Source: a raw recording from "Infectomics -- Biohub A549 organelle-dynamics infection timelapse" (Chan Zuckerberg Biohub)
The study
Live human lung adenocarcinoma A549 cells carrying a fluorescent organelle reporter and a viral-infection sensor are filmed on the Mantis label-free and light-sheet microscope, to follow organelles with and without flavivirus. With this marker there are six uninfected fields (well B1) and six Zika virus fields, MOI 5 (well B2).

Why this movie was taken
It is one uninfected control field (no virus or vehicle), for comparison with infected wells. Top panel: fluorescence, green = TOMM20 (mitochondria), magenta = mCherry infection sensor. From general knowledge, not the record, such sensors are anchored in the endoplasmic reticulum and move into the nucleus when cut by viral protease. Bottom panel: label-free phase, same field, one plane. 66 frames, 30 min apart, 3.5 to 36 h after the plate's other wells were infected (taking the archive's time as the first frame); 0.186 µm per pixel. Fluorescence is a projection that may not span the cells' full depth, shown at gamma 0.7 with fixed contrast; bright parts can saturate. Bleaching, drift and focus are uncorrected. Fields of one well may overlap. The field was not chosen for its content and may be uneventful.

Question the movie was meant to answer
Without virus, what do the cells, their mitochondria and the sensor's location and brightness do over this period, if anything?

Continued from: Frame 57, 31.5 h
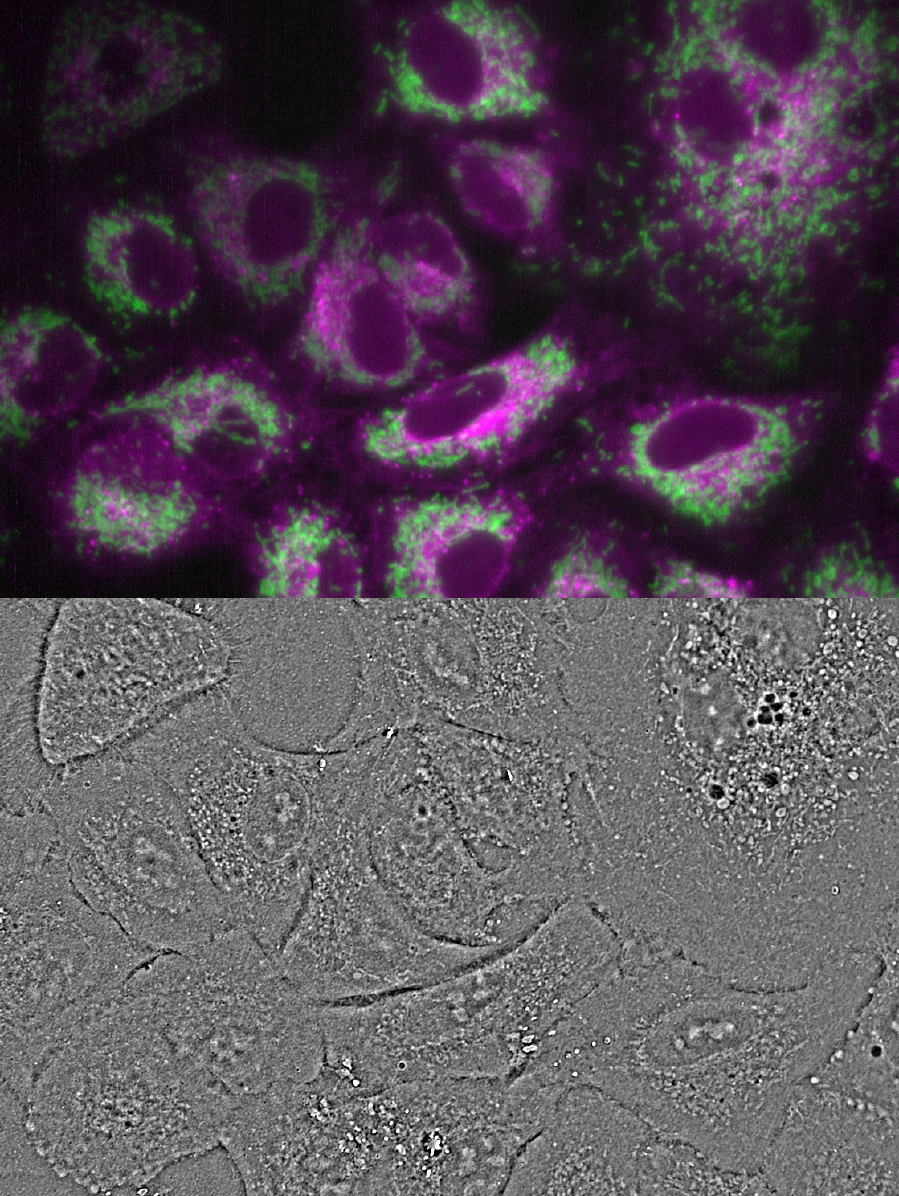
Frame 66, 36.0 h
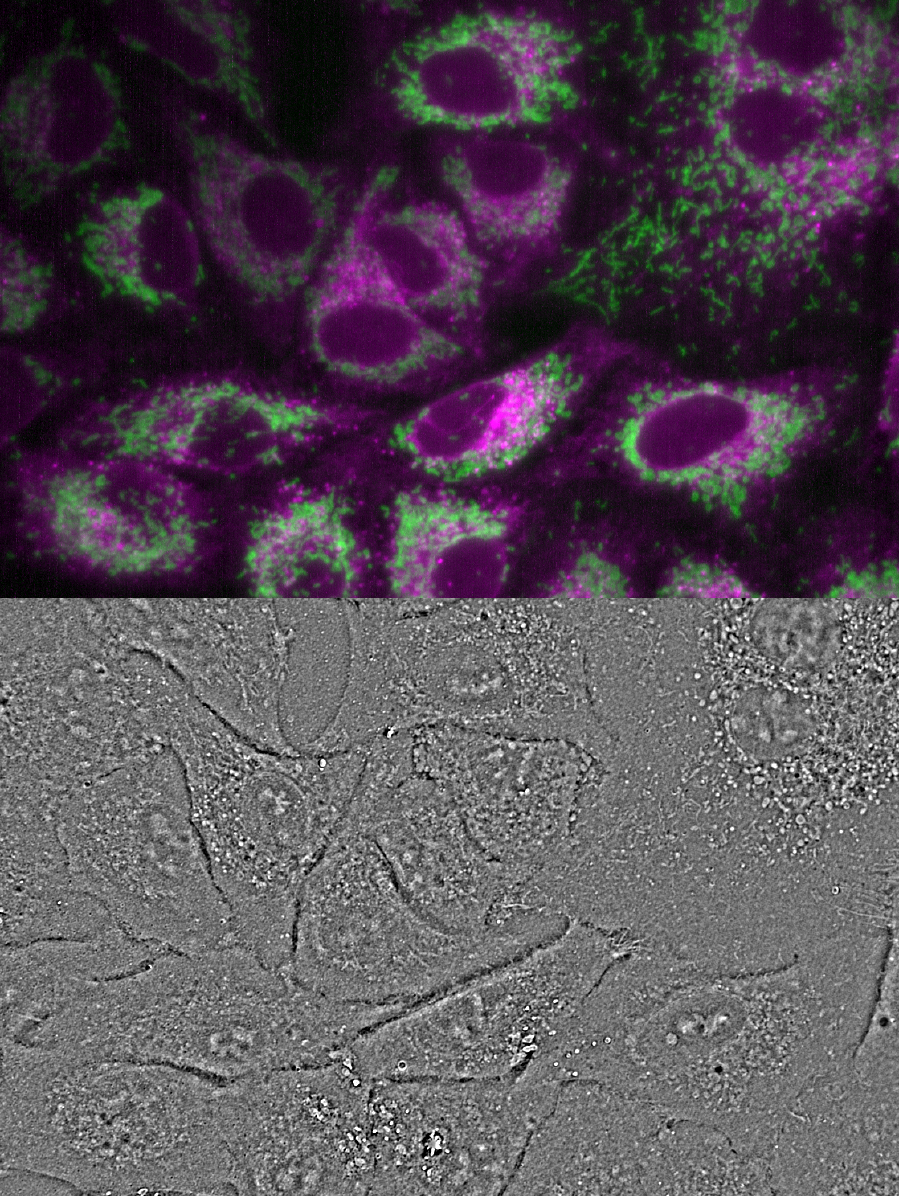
The ninth mitosis finishes, so the uninfected culture was still cycling late in the movie. The upper-left cell, drawn in at 31.5 h, has cleaved into two dim cells by 32.0 h; both flatten over the next hour or two, with tubular mitochondria beside evenly sensor-positive nuclei.

The binucleate cell pushes mitochondria toward its neighbours again: scattered short pieces at 33.0 h become long, roughly parallel tubules by 35.5–36.0 h, probably from fusion and transport along microtubules aligned by spreading. Its phase-dark bodies are no longer evident by 34.5 h, so they were transient or moved out of the plane. The formerly scalloped cell keeps a smooth, flat margin to the end, so its repeated contractions were reversible.

The upper member of the elongated pair swings its nucleus from upright to crosswise between 33.5 and 35.5 h. Below it, the lower member keeps its sensor concentrated alongside the nucleus, and the sensor line across the nucleus persists and looks branched by 36.0 h, probably ER-lined folds.

Without virus, then, mitochondria fluctuate but stay tubular outside mitosis, no death is seen, and nuclear sensor stays at roughly half to 0.6 of the perinuclear level, with no sustained rise.

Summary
These A549 cells cycle, spread and tighten into a more continuous sheet throughout the movie, while their mitochondria are rebuilt around each division. At 3.5 h they are spread, with mostly tubular TOMM20-labelled networks. Nine divisions follow: five between about 9.5 and 16 h (one probable, partly outside the field), none seen until 22.5 h, then four by 32.0 h. A further cell, mostly beyond the field edge, probably divides at 24.0–24.5 h. Each dividing cell rounds, its mitochondria shorten, and the even nuclear sensor signal disappears where visible, as expected when the envelope opens. Daughters flatten, regain that signal and rebuild tubules over the next hours. Kinase-driven DRP1 fission, then fusion and microtubule transport, probably underlies this cycle, as in other cells [PMC8595210], but none was measured.

Recent sisters often hold their mitochondria on opposite outer sides, then lose that layout as nuclei and organelles reposition. Gaps mostly narrow. One daughter of the first division migrates away and releases its tail (25.0–25.5 h). A daughter of the second division grows a scalloped margin in repeated bouts (18.0–19.0 h, from 20.5 h, and 28.0–31.0 h) and is smooth by 32.0 h. No death is seen.

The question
The movie answers this clearly for behaviour and well for sensor location. Without virus, the cells divide, move and survive, and mitochondria stay mostly tubular outside mitosis, with reversible rearrangements (3.5, 17.5 and 36.0 h). The sensor remains mainly perinuclear and cytoplasmic. Dim, even nuclear signal is present from the start, disappears in mitosis (10.0, 15.5 h) and returns in daughters (11.0, 16.5 h); across nuclei it stays at about 0.5–0.6 of the perinuclear level from 3.5 to 35 h. By the same measure, one infected field rises from about 0.7 to 1.0 by 15.5 h, so a release of that size would have been noticed. Total sensor brightness does change, rising about 1.7-fold from 9.5 to 20 h, dipping near 26 h and rising again, but other uninfected fields fluctuate in step, so imaging or a well-wide effect, not these cells, probably causes it. Cytoplasmic sensor looks more diffuse and less punctate late (36.0 h), which focus may exaggerate.

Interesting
1. The binucleate cell never divides in 32.5 h, while its outer mitochondria repeatedly shorten and lengthen, and its perinuclear cytoplasm looks granular at 36.0 h. It may be polyploid and arrested or senescent (non-division certain, cause speculative). DNA content, p21, EdU and senescence staining would test this; faster imaging would separate fission from transport.

2. In one daughter of the fifth division, a nuclear notch containing mitochondria appears by 17.0 h, smooths by 19.5 h, returns by 23.5 h and smooths by 24.5 h. Organelles or cytoskeleton may press on a soft nucleus (recurrence fairly sure, cause uncertain). Three-dimensional imaging of lamin and microtubules, with nocodazole or myosin inhibition, would test this.

3. One cell concentrates sensor beside its nucleus from 30.5 h, in a patch poor in mitochondria, and a sensor line crosses its nucleus from 28.0 h to the end. These may be ER stacks and envelope folds, reporter overexpression or ER stress (pattern clear, meaning a guess). An independent ER marker, lamin, BiP staining and an uncleavable sensor would discriminate.

